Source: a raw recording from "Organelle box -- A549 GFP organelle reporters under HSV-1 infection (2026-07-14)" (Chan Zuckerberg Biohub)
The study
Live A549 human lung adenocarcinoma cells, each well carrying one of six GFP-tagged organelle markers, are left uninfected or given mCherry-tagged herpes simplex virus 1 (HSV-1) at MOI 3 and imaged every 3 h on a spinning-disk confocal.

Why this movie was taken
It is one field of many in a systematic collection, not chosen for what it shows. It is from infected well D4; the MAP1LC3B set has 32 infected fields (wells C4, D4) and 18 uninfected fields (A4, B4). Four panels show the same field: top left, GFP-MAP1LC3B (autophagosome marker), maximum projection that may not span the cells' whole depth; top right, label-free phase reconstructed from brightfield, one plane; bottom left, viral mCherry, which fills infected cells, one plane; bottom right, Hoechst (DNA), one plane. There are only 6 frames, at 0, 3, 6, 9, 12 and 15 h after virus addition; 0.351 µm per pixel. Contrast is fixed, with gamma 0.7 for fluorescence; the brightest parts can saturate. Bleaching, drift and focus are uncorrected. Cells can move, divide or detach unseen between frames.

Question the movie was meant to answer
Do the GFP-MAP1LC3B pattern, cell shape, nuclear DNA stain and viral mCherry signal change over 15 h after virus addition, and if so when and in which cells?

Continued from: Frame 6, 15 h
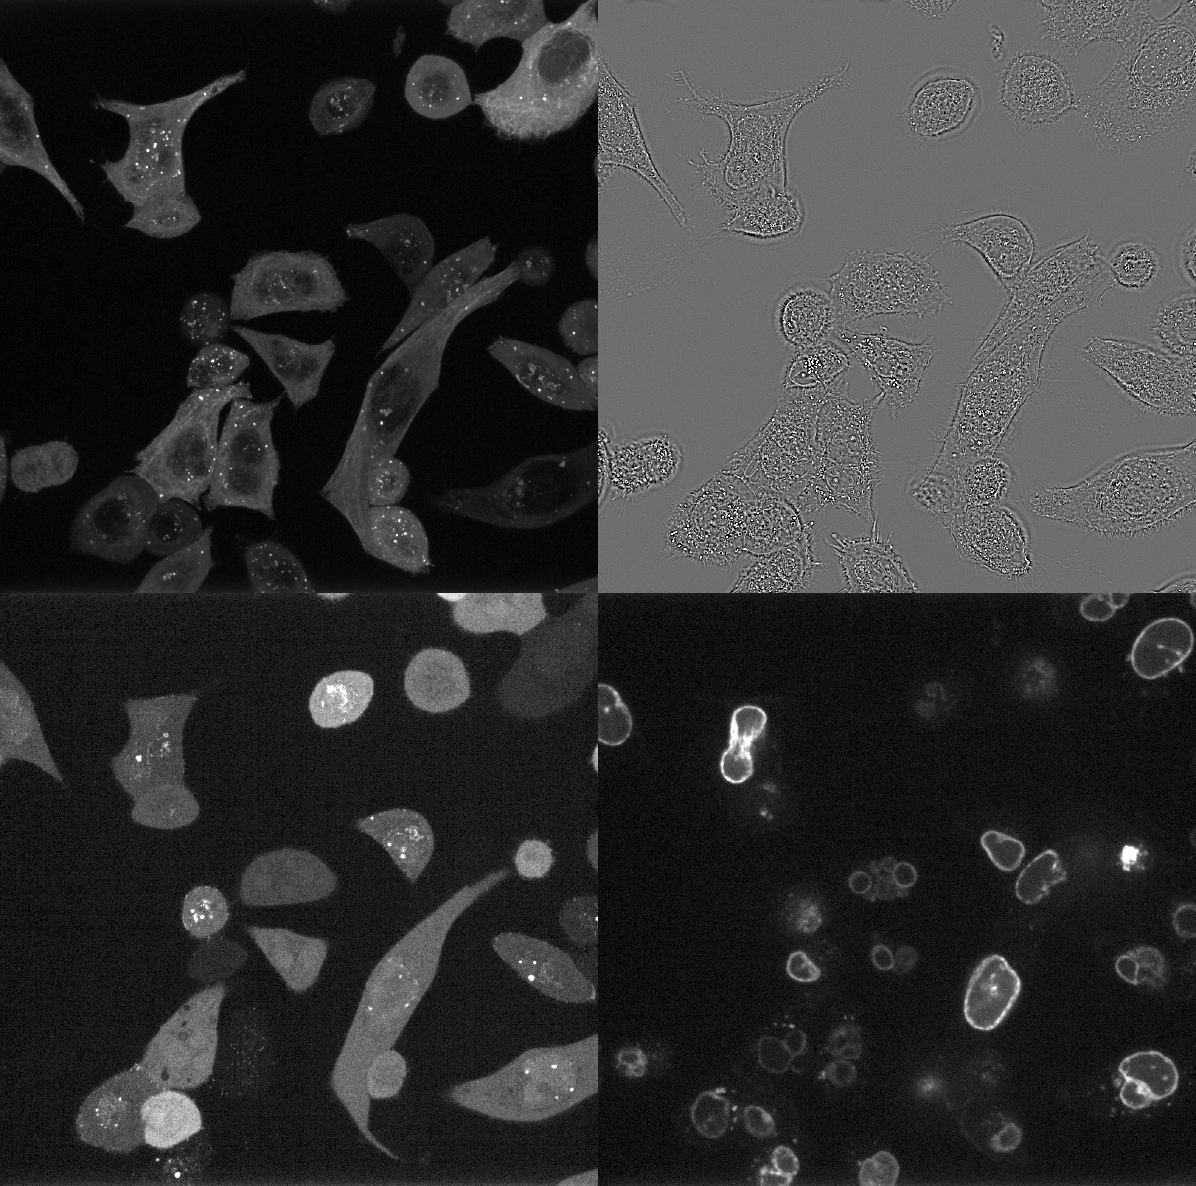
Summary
HSV-1 needs the host nucleus to express and copy its genome, while LC3 reports the autophagosomes and related membranes that handle cytoplasmic cargo. At 0 h the A549 cells lack viral mCherry and already differ in LC3 puncta. By 3 h, with mCherry barely detectable in one rounded cell, most cells contract, fibrous LC3 fades in the largest, and puncta rise sharply in the lower-left cluster. mCherry appears in a few cells at 6 h, spreads by 9 h and reaches most cells by 12–15 h, probably because dose and timing vary. Stained chromatin gathers at the nuclear rim, beginning by 3 h and plain by 6 h, consistent with replication compartments pushing it outward; one mCherry-negative spindle cell does this too. Bright mCherry foci form inside several of these nuclei from 9 h, and granules beside some nuclei later. LC3 puncta rise and fall in mCherry-positive and negative cells alike. One right-hand cell's DNA collapses, but most cells stay attached and some re-spread.

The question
This movie, with companion fields, answers it partly. Viral mCherry changes clearly: absent at 0 h, at the detection limit at 3 h, present in a few cells at 6 h and most by 15 h. Nuclear stain also changes: about a third of measured nuclei are brighter at the rim than inside by 6 h, in this and two other infected fields, against none in three uninfected ones. Cell shape changes by 3 h, mostly before mCherry: cells cover 49% of this field at 0 h, 35% at 3 h and 27% at 15 h, while the uninfected fields fill in. Infection therefore probably drives the contraction, although some cells later re-spread. LC3 changes cell by cell, most strongly in the lower-left cluster at 3 h and two rounded mCherry-negative cells at 12 h, without a consistent link to mCherry. Absent mCherry does not prove a cell uninfected, and a measure of autophagic flux is needed.

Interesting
First, a bottom-edge cell left of centre holds bright mCherry foci with little diffuse signal from 9 to 15 h. At 12 h the main foci lie inside its rim-stained nucleus, so they are probably viral protein concentrated there, perhaps at assembly sites, rather than engulfed material. Their place is clear, their nature uncertain. Knowing what mCherry is fused to, and staining capsid protein and viral DNA, would test this.

Second, the right-hand rounded cell keeps, and slightly increases, diffuse mCherry at 12 and 15 h after its DNA collapses. Its plasma membrane may still be largely intact, as in early apoptosis; I am moderately confident. A membrane-impermeant dye plus a caspase reporter, with and without caspase inhibition, would test this.

Third, the central-right nucleus is smooth at 3 h, folded in the narrowed cell at 9 h, and smooth again at 12 h. Changing cytoskeletal force may fold it, with viral swelling helping to reopen it. The shape change is clear, the mechanism speculative. Faster 3D imaging with myosin or viral DNA polymerase inhibition would separate these.

